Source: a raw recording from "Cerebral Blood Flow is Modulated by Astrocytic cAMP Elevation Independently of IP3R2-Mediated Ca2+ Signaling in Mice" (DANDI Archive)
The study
Astrocytes wrap the brain's blood vessels. The authors ask whether raising astrocyte cAMP changes vessel diameter, and whether that needs calcium release through the IP3 receptor type 2 (IP3R2). bPAC, a bacterial enzyme that makes cAMP under blue light, is expressed in mouse cortical astrocytes by AAV.

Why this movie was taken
It is one of many recordings of bPAC and control mice given a blue-light pulse; it was not chosen for what it shows and may be uneventful. Male mouse, 12 weeks, ketamine-xylazine anaesthesia; somatosensory cortex from above, one-photon macroscope. The file's strain field reads B6.129S4-Itpr2^(tm1Kmik), an IP3R2-knockout line, but the caption does not give this animal's genotype. Albumin-mScarlet labels plasma, so surface vessels are bright; cAMP and calcium are not shown. Left: fluorescence. Right: smoothed change from the first 18 s, -5% black to +5% white; bright lines on both walls mean widening, dark lines narrowing, one of each movement. Blue light 18.9-19.9 s; its camera leak can dim all vessels. Clip 0-119.2 s, 150 frames, 0.8 s apart (4 raw frames averaged), an excerpt of a longer recording. Sideways shifts were corrected and broad brightness changes divided out; even brightening of vessels can reflect background bleaching. Scale not recorded.

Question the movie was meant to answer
Does the diameter of surface vessels change after the light pulse, and if so in which direction, when and in which vessels?

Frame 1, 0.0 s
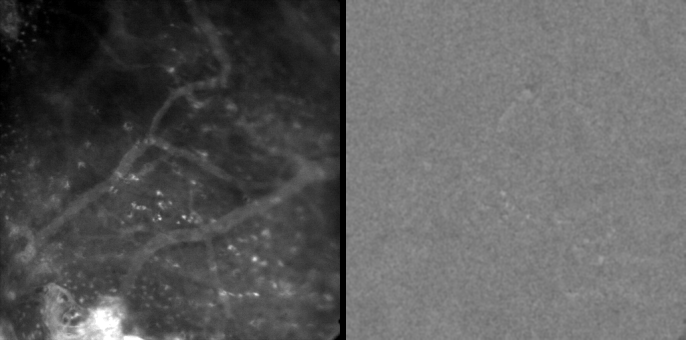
The pial vessels on the surface of somatosensory cortex are at resting tone here, about 19 s before the light pulse. Albumin-mScarlet fills their plasma and marks the lumen: one long vessel gives off a side branch midway along its course, and a broader trunk collects or supplies several finer branches. Arteries and veins cannot be told apart from this frame alone. The scattered bright spots outside the lumens are probably perivascular or meningeal macrophages that have taken up albumin, and the intense patch at the window's edge may be leaked tracer or meningeal tissue.

In arteries, smooth muscle holds the wall partly contracted, so diameter can move either way. Astrocyte endfeet wrap vessels within the cortex and underlie the pial surface, where they can release vasoactive signals or alter potassium and metabolites. Blue light will make bPAC raise cAMP in astrocytes, testing whether that changes tone; if this animal lacks IP3R2, any response would not need calcium release through that receptor.

The change map is nearly flat, with no paired lines along the walls, so calibre sits at its baseline average. Faint brightening within one segment of the long vessel and at a few spots is not evidence of widening.

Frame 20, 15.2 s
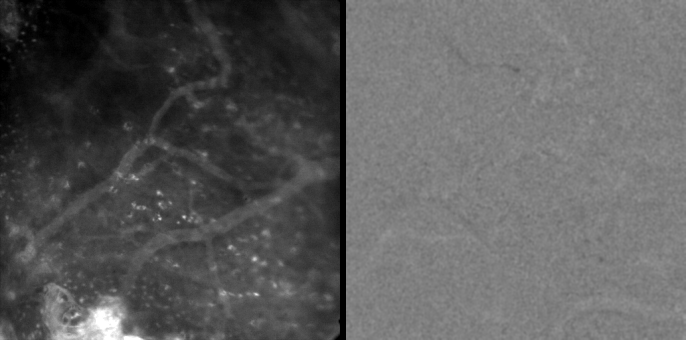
The long vessel and its side branch narrow together and recover before any blue light, while the broad trunk holds its calibre. At 12.8-13.6 s dark lines run along both walls of the long vessel just below the branch point, the thinner segment above it darkens as a single band, and the side branch darkens too. The long vessel loses about 2-4% of its width and is back near rest by 15.2 s; the trunk varies by only about 0.4%.

A change shared along one branching tree but absent from the trunk is what spontaneous contraction and relaxation of smooth muscle would produce, so the long vessel is probably an artery and the trunk a vein, though flow direction is not shown. Slow spontaneous oscillation of pial arteriole diameter (vasomotion) is known in mice (PMC12096159). Slight movement may add to the signal, since the thin segment also shifts sideways a little.

Small vessels act separately. A fine vessel crossing the lower long vessel fills with plasma at 4.8 s and is dim by 10-15 s, and another beside the upper long vessel is dark at 15.2 s. No blue light has been delivered, so bPAC cannot be driving any of this. A later response must exceed these swings or outlast them.

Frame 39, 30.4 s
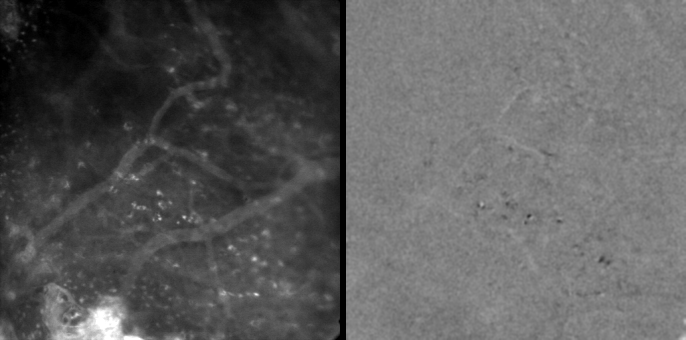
The long vessel swings to slightly wider than rest just before the light pulse and shows no further clear change in the 10 s after it. At 16.0-17.6 s bright lines follow both walls below the branch point and the side branch brightens too; the long vessel is about 1-4% wider, then returns to baseline by about 20 s. A faint line at 30.4 s resembles that earlier swing but is weaker. The crossing fine vessel also begins refilling at 17.6 s, before the light, and stays filled until about 23 s. The broad trunk stays flat apart from the camera leak in the 19.2 s frame.

One vessel changes with the pulse. The broad, blurred vessel at the far corner darkens in its outer part at 19.2 s, becomes a patchwork of bright and dark stretches by 20.8 s and recovers by about 26.4 s. The patches stay in place for several seconds, so a bolus of packed red cells passing through is unlikely; altered blood streaming or local displacement fits better. The onset, within a second, is early for muscle relaxing through astrocyte cAMP, and one event cannot separate a light effect from coincidence.

The presumed macrophages develop dark-bright edges from 17.6 s, so the tissue is probably shifting slightly.

If astrocyte cAMP has risen, it has not yet visibly changed tone in the long vessel or trunk; a slower response remains possible.

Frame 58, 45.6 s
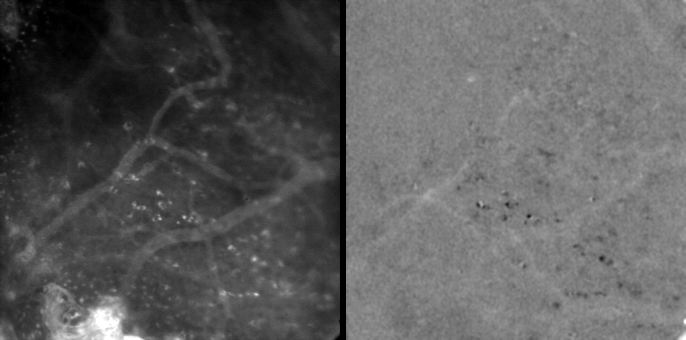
The long vessel widens briefly and then narrows, repeating swings of the size it made before the light, so the pulse has still not produced a lasting calibre change. Around 33.6-34.4 s its segments widen together by about 1-4% while the side branch brightens; by 37.6 s they are back at or below resting width, and the thinner segments narrow again near 43-44 s. A change shared between segments points to relaxation and contraction of arterial muscle more than to one wall moving, although the bright line lies mainly on one side, where the other wall is overlain by dimming cells. The timing, some 14 s after the pulse, would suit a slow response, but a similar widening preceded the light.

The crossing fine vessel fills weakly at 36-39 s and again near 44-46 s.

By 43.2-45.6 s, the lower long vessel and the broad trunk brighten faintly across their lumens. This suggests more labelled plasma relative to red cells, or bleaching of the surrounding tissue, rather than movement of the walls. The presumed macrophages are increasingly dark, which tissue shift alone does not explain: their trapped tracer is probably bleaching while flow renews the plasma, though a focus change could contribute.

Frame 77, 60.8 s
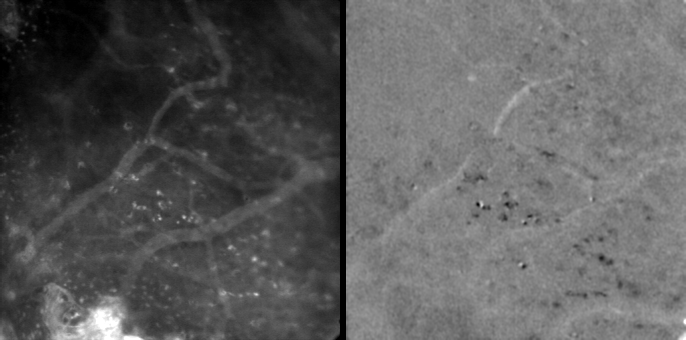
The long vessel widens again, narrows again and settles at no new calibre. It is about 1-2% wider than rest at 47.2-48.0 s, when the segment above the branch point brightens sharply, and about 1-4% narrower at 57.6-58.4 s. The swings remain shared along the vessel, which supports vasomotion in an artery, but their spacing is uneven and they match the ones seen before the light.

The flash at 60.0-60.8 s is different. The same segment reaches its brightest signal so far, about 1% above its starting level, yet the vessel has only returned from the narrowing to about its resting width. More labelled plasma relative to red cells in that stretch explains this better than dilation. Between flashes the segment no longer falls quite to its starting brightness, which bleaching of the surrounding tissue could also cause.

The side branch carries a dark mark along one edge, present since about 27 s and slowly strengthening, so it probably marks dimming cells or slow displacement at the wall rather than a new calibre change.

The broad trunk keeps its faint, slow brightening, with a width only about 1% above rest. Some 40 s after the pulse, sustained dilation or constriction is not evident.

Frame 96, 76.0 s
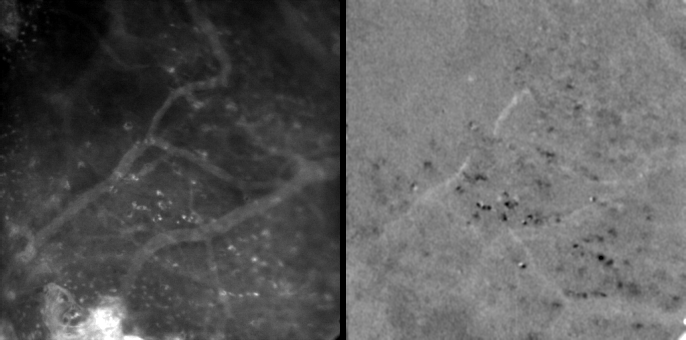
A fine vessel fills with labelled plasma more strongly than at any time so far, while the larger pial vessels keep close to their resting calibre. This thin vessel crosses the lower long vessel and runs past the broad trunk. It brightens from about 64 s, is brightest along its course at 71.2-73.6 s and is fading by 76.0 s. It filled more weakly near 5 s and 18 s, before the light, and near 37 s and 45 s afterwards, so its filling does not need bPAC. It is barely visible in the fluorescence itself, so its single line probably marks the whole lumen: plasma-rich blood passing through, or brief opening of a small vessel. Because it crosses the pial vessels, it may be meningeal. Another fine vessel, beside the upper long vessel, flashes separately near 63.2 s, which argues against one coordinated signal from astrocytes.

The long vessel's upper segment dims to near its starting level at 71.2 s, when it is also about 3% narrower than at rest. It is bright again at 76.0 s without regaining width, so this flash reports more plasma in the lumen rather than dilation. Tone and plasma content therefore both vary here, and brightness alone does not give calibre. Neither dilation nor a bPAC effect is shown.

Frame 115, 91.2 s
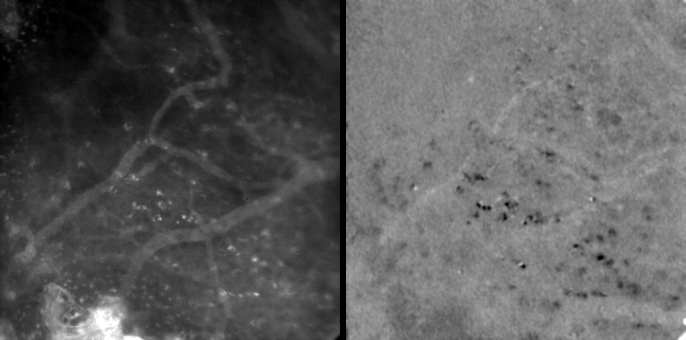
The long vessel's plasma signal falls back from its last flash, still without a lasting calibre change some 70 s after the light. Its upper segment stays bright through about 82 s although it is some 3% narrower than at rest near 78 s, then regains resting width at 84.8-85.6 s and is fainter by 88-91 s. Bright while narrow fits a plasma-rich stretch of blood; the later recovery of width fits relaxing muscle. The irregular spacing argues against a fixed vasomotor rhythm.

The fine vessel crossing the long one fills again at 82.4-86.4 s and is almost empty at 89.6 s. Repeated filling favours intermittent flow through a small vessel over one isolated plasma-rich stretch.

The side branch carries a dark mark with a bright band beside it; the mark has lasted for a minute, so it indicates slow displacement or dimming cells at the wall rather than a change in tone. The broad trunk keeps its slow, faint brightening, with a width about 1% above rest, too little to separate slight dilation from plasma fraction or background bleaching.

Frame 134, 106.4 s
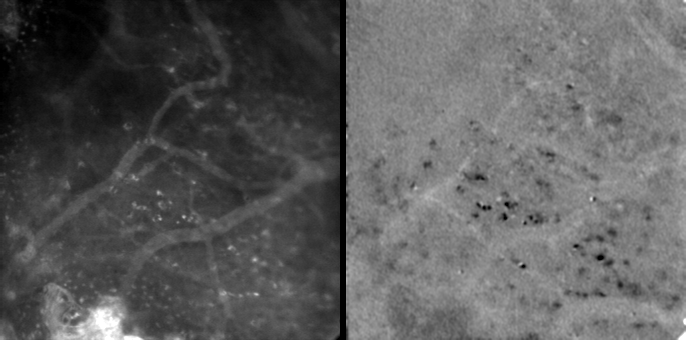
The pial vessels keep fluctuating around their resting calibre, with no sustained dilation or constriction almost 90 s after the light pulse. The long vessel's upper segment is faint at 93.6-96.0 s, then brightens at 96.8-100.8 s as the vessel widens by roughly 1-2%, and weakens by 104.0 s. Below the branch point, a thin line on one side lasts through 101.6 s. The swing is no larger than the one before the light, so ordinary variation in tone explains it.

The fine vessel crossing the long one fills moderately from about 93 s to 99 s and more strongly at 102.4-105.6 s, and is fading by 106.4 s. Its flow may be gated by tone changes upstream. The stronger filling comes as the long vessel's signal is falling, so a single shared astrocyte signal is unlikely.

The side branch carries a diffuse bright band bordered by the lasting dark mark on one side, again favouring displacement or dimming cells over widening. The broad trunk's slow brightening continues without a distinct wall pair.

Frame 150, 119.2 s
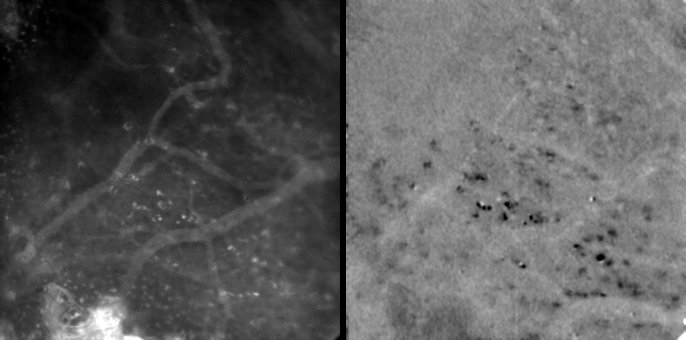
The long vessel narrows once more and recovers, and the pial vessels end the clip near resting calibre, 99 s after the light pulse. At about 108-110 s its segments narrow together by roughly 2-4%, as strong a narrowing as the one before the light, while the broad trunk does not narrow. By 113.6-114.4 s it has recovered to about resting width and its upper segment brightens, then fades by 116-119 s. Shared narrowing and recovery so late in the clip shows that the arterial muscle, if this is an artery, still varies its tone as it did at the start.

The fine crossing vessel empties by 108.8 s, fills again at 116.0-117.6 s and is fading at 119.2 s. Rhythmic tone upstream could gate its flow, though breathing motion aliased by the frame rate could mimic this. The side branch and broad trunk keep their weak, diffuse brightening, which plasma fraction or background bleaching can explain.

Any astrocyte cAMP rise did not visibly reset surface-vessel tone. With bPAC expression and genotype unconfirmed, that says nothing about whether IP3R2 is required.

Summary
Smooth muscle sets the calibre of pial arteries, and astrocytes can influence it through signals near their endfeet. Albumin-mScarlet reports only plasma in the lumen, so cAMP, calcium and muscle tone are inferred. The long vessel varied its calibre before and after the light pulse (18.9-19.9 s): it narrowed by about 2-4% at 13 s, widened at 16-18, 34 and 47 s, narrowed at 58 s and again at 109 s. The swings were shared along the vessel and absent from the broad trunk, so the long vessel is probably an artery showing irregular vasomotion. Some of its brightest flashes, at 60 and 76 s, came without widening and more likely report plasma content. A fine vessel crossing it filled near 5 and 18 s, then near 37, 45, 72, 84, 93-99, 104 and 117 s. The far corner vessel changed patchily from 19.2 to about 26 s. The trunk brightened slowly and continuously to the end; control mice given light brighten similarly, so this needs no bPAC. The presumed macrophages dimmed progressively.

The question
I saw no sustained dilation or constriction through 99 s after the pulse. A change of several percent lasting tens of seconds is unlikely in the long vessel or trunk; a smaller or briefer one is not excluded. The side branch could not be judged, because its wall is overlain by dimming cells. At 30.4 s there is no convincing early response. At 60.8 s the long vessel is bright but at resting width, and the better candidates for widening, near 34 and 47 s, do not exceed the swing before the light. At 91.2 and 119.2 s its width is near rest, and the trunk is only about 1-2% wider, too slight to separate from background bleaching. Another recording from the same mouse shows bright lines on both walls from about 31 to 55 s, so a dilation of that kind can be seen with this method but did not occur here. Light alone can dilate arterioles in naive mice under ketamine-xylazine (PMC5290324), so even a clear response would need light controls. Arteries were not confirmed, and bPAC expression and genotype are not given, so the movie cannot show whether cAMP acts on vessels or needs IP3R2.

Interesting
1. The long vessel's segments change width together while the trunk does not. This fits arterial vasomotion, though movement or focus may contribute. The coordination is fairly secure, the muscle cause is inferred. Two-photon diameter measurements with a smooth-muscle calcium reporter, including trials without light, would test it.

2. The fine crossing vessel fills repeatedly, beginning before the light, at uneven intervals with a gap from about 50 to 63 s; only the later fills come about 10-13 s apart. Upstream tone may gate its flow, or it may be a meningeal vessel moving with aliased breathing. The repetition is secure, the cause is not. Faster imaging with respiration recording and red-cell line scans would separate these.

3. The corner vessel changes within a second of light onset and recovers about 6 s after the pulse ends. Altered streaming, local displacement or a direct light effect are possible; the event is clear but single. Repeated pulses with this vessel in focus, in control mice too, would show whether light drives it.

